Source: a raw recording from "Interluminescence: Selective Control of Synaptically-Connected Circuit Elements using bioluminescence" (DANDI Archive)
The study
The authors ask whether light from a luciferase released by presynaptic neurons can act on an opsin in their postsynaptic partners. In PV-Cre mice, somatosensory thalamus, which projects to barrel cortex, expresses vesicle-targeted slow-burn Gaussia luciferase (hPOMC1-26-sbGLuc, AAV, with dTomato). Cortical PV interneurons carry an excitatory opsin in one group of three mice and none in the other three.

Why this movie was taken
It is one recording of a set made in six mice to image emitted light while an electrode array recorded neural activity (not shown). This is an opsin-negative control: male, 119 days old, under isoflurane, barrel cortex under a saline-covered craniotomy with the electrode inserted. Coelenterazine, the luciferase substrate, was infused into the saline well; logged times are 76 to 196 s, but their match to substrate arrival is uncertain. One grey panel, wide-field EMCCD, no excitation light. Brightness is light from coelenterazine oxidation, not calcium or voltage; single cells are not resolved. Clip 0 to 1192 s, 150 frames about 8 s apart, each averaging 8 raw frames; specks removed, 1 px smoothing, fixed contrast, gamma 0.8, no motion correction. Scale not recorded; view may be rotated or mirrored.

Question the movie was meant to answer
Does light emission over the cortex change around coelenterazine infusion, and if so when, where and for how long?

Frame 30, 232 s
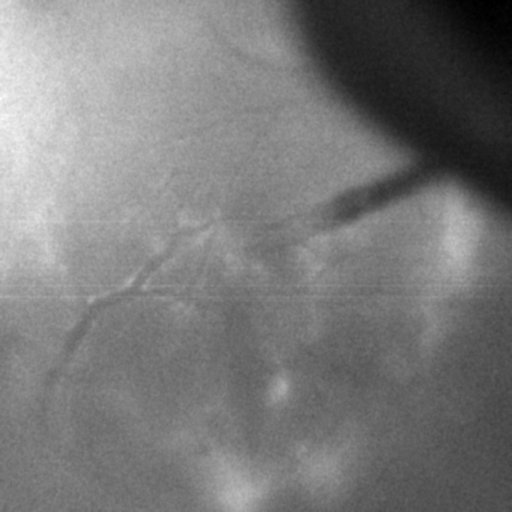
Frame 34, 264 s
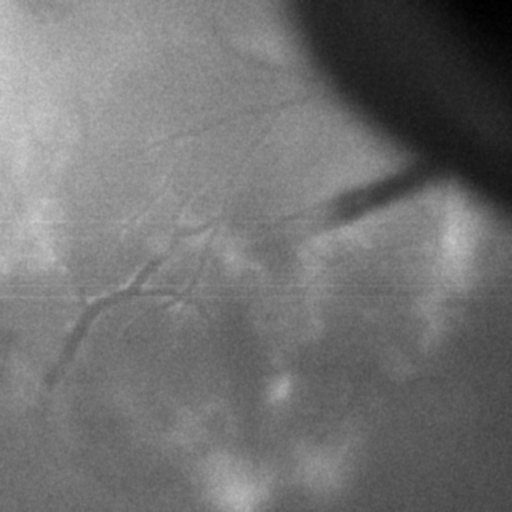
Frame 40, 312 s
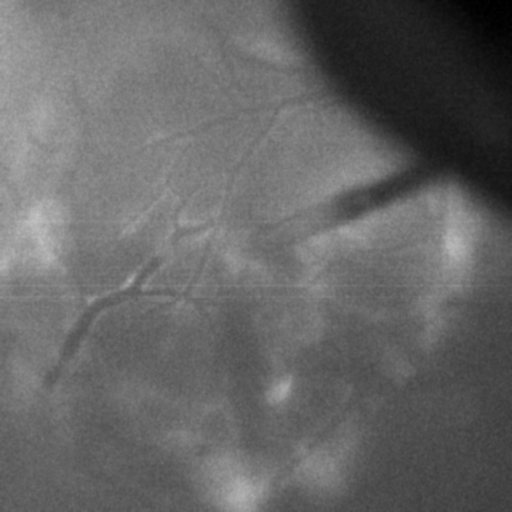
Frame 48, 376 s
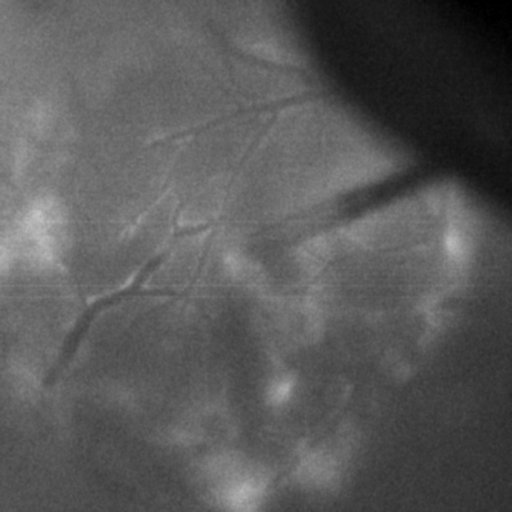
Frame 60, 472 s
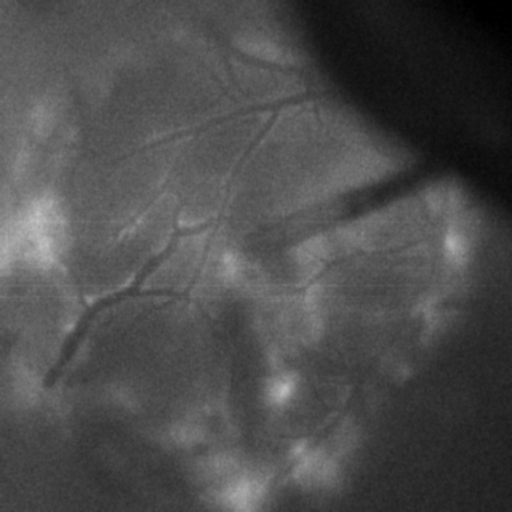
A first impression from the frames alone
Haemoglobin shadow of the main vessel more than doubles at constant width after the infusion has ended. Frames and notes: the vessel and side branch darken from 232 s to the end without widening, although their surroundings dim. Knowledge: an absorbing vessel removes an amount of light set by what comes from beneath it, so light added above cannot deepen the absolute shadow. Inference: the vessel may act as a depth reporter, revealing slow growth of light from tissue beneath that whole-field brightness hides. This is the most plausible route to a delayed thalamic terminal signal here. Clearer saline or better focus would also deepen the shadow.

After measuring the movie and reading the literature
Vessel shadow deepens as overlying glow fades
After a light-making chemical is washed over a mouse's brain, the dark outline of one surface vessel deepens about 2.4-fold without widening while the general glow fades; this may mean that more of the light now comes from beneath, but gradual clearing of the glowing fluid could look the same and was not tested.

The tests that would decide the cause cannot be run: there are no reflected-light images, no vehicle or luciferase-free animal and no direct depth measurement. What can be checked is the observation, and it is right for the lower trunk of the main vessel. From 232 s to the end its shadow deepens x2.43, its area grows x2.49 and its width stays 12.5 pixels, while its flanks dim from 1066 to 701. The side branch reaches only x1.39. Among vessel segments chosen on early frames, 21 of 26 deepen while all 26 dim alongside. Coding, saturation and drift do not explain it.

A vessel mostly removes light arriving from around and beneath it. When luminous fluid arrived, the trunk's flank tripled but its shadow barely changed (115 to 137). I therefore favour, at about 50%, a shift of emission from fluid over the cortex into pial and shallow tissue as glow above fades. Late in the movie 115 of 771 blocks brighten, including 65 of the 193 brightest.

Several measurements speak against a confident version. From 232 s only 8 of 771 blocks brighten absolutely and 756 dim. In other3 shadows deepen although at most 1 of 801 blocks brightens late. The electrode, which contains no blood, shows a growing shadow near its tip (86 to 467), but that shadow was already 535 at 120 s and vanished when a glowing layer climbed the shaft. A hazy layer that comes and clears would do the same. Patch contrast and vessel contrast also rise together (r=0.95). Against a single clearing factor, different vessels change by very different amounts (1.45 to 3.21) and bright bands beside the vessel rise then fade. I give haze about 30%, fading glow over the vessel about 12%, and the rest to focus, blood and display.

Repetition is partial. Early-selected medians are 1.10, 1.23 and 0.90 in three other mice. In the second opsin-negative mouse the mid-craniotomy vessels weaken (x0.70, x0.91) while a rim vessel grows x2.9; the electrode of the opsin-positive mouse shows no tip-specific growth. The step to thalamic terminals is not supported.

The paper reports one region-average trace beside the electrode and nothing on vessel shadows in the passages read. A review already warns that such light may report cofactor distribution. The remaining lesson is practical: in topical coelenterazine experiments, average brightness mixes a glowing, possibly hazy fluid with tissue light, and vessel shadow cannot separate them without an independent check of clarity.

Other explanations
1. Scattering haze in the glowing fluid that clears: about 0.30 alone, and possibly a share of any other cause. For: electrode-tip dip and recovery, common gain of patch and trunk contrast, nearly flat mean flank brightness (about 540) late while contrast rises. Against: one factor does not fit all vessels (area ratios 1.45 to 3.21, noise-based errors 0.02-0.11), though sources differ locally; bright bands by the vessel rise then fade (mainB 58, 168, then negative); trunk depth did not drop on fluid arrival. Upper-shaft contrast changed only from about 0.5-0.57 to 0.64-0.70, but it may lie above the layer, so it does not bound haze over the vessel.
2. Perivascular or pial glow over the lumen, filling the shadow and then fading: about 0.12 as main cause. Bright bands are measured at mainB, mainC, loop and thin2; the lower trunk has little, and the electrode is not explained.
3. Focus or local blur: about 0.04, against constant width and edge.
4. Dilation or more haemoglobin: about 0.03, against constant width and the similar blood-free electrode tip.
5. Display, saturation or drift: about 0.01.
6. Thalamic-terminal light specifically: not separable here and included in the leading reading only as a minority case. The strongest growth is in vessels near bright rim tissue; other2's mid-craniotomy vessels weaken.

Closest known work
Nearest opened: PMC10861157 (passages), a review warning that bioluminescence can report distribution of the cofactor rather than activity and that haemoglobin and scatter limit localisation. Same principle; it gives no vessel shadow over time.
PMC11213259 (passages opened): choroid plexus; light spreads and decays as coelenterazine diffuses after ventricular delivery. Delivery-limited light is the same; vessel shadows and cortex differ.
PMC8752598 (opened): same recordings, region-average trace only.
PMC12175009 (word search of the paper only): intravenous luciferin kinetics; no vessel passage returned.
PMC4873808 (abstract only): injected Gaussia luciferase makes vessels bright, the opposite geometry.
What is left as new: only the measurement that vessel and electrode shadows change while glow falls after topical coelenterazine. Eight searches found no use of such shadows as a depth gauge; that is a limited search.

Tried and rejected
- General repetition across mice: suggested by late-selected vessels (26/28, 21/21, 27/29), rejected with early-selected ones.
- Electrode as clean proof of a depth shift: offered at first from 232 s onward; weakened once 120-152 s was included, because the tip shadow dips and recovers, and because other4's electrode does not repeat it.
- Clearing limited to about x1.9 by the upper shaft: withdrawn, since that part may stand above the glowing layer.
- General absolute tissue brightening: not found from 232 s (8 of 771 blocks).
- Local blur, gamma/quantisation and drift: rejected for the lower trunk.
- Surface-lamp effect: small at the lower trunk, but upper trunk C and the side branch roughly doubled as fluid lit up (50 to 119, 38 to 89), so not excluded there.
- Depth as a mirror of outside glow: strong correlation (-0.91, -0.96) but different fitted time constants (687 s against 189 and 265 s); not decisive.
- First alignment script failed, rerun.

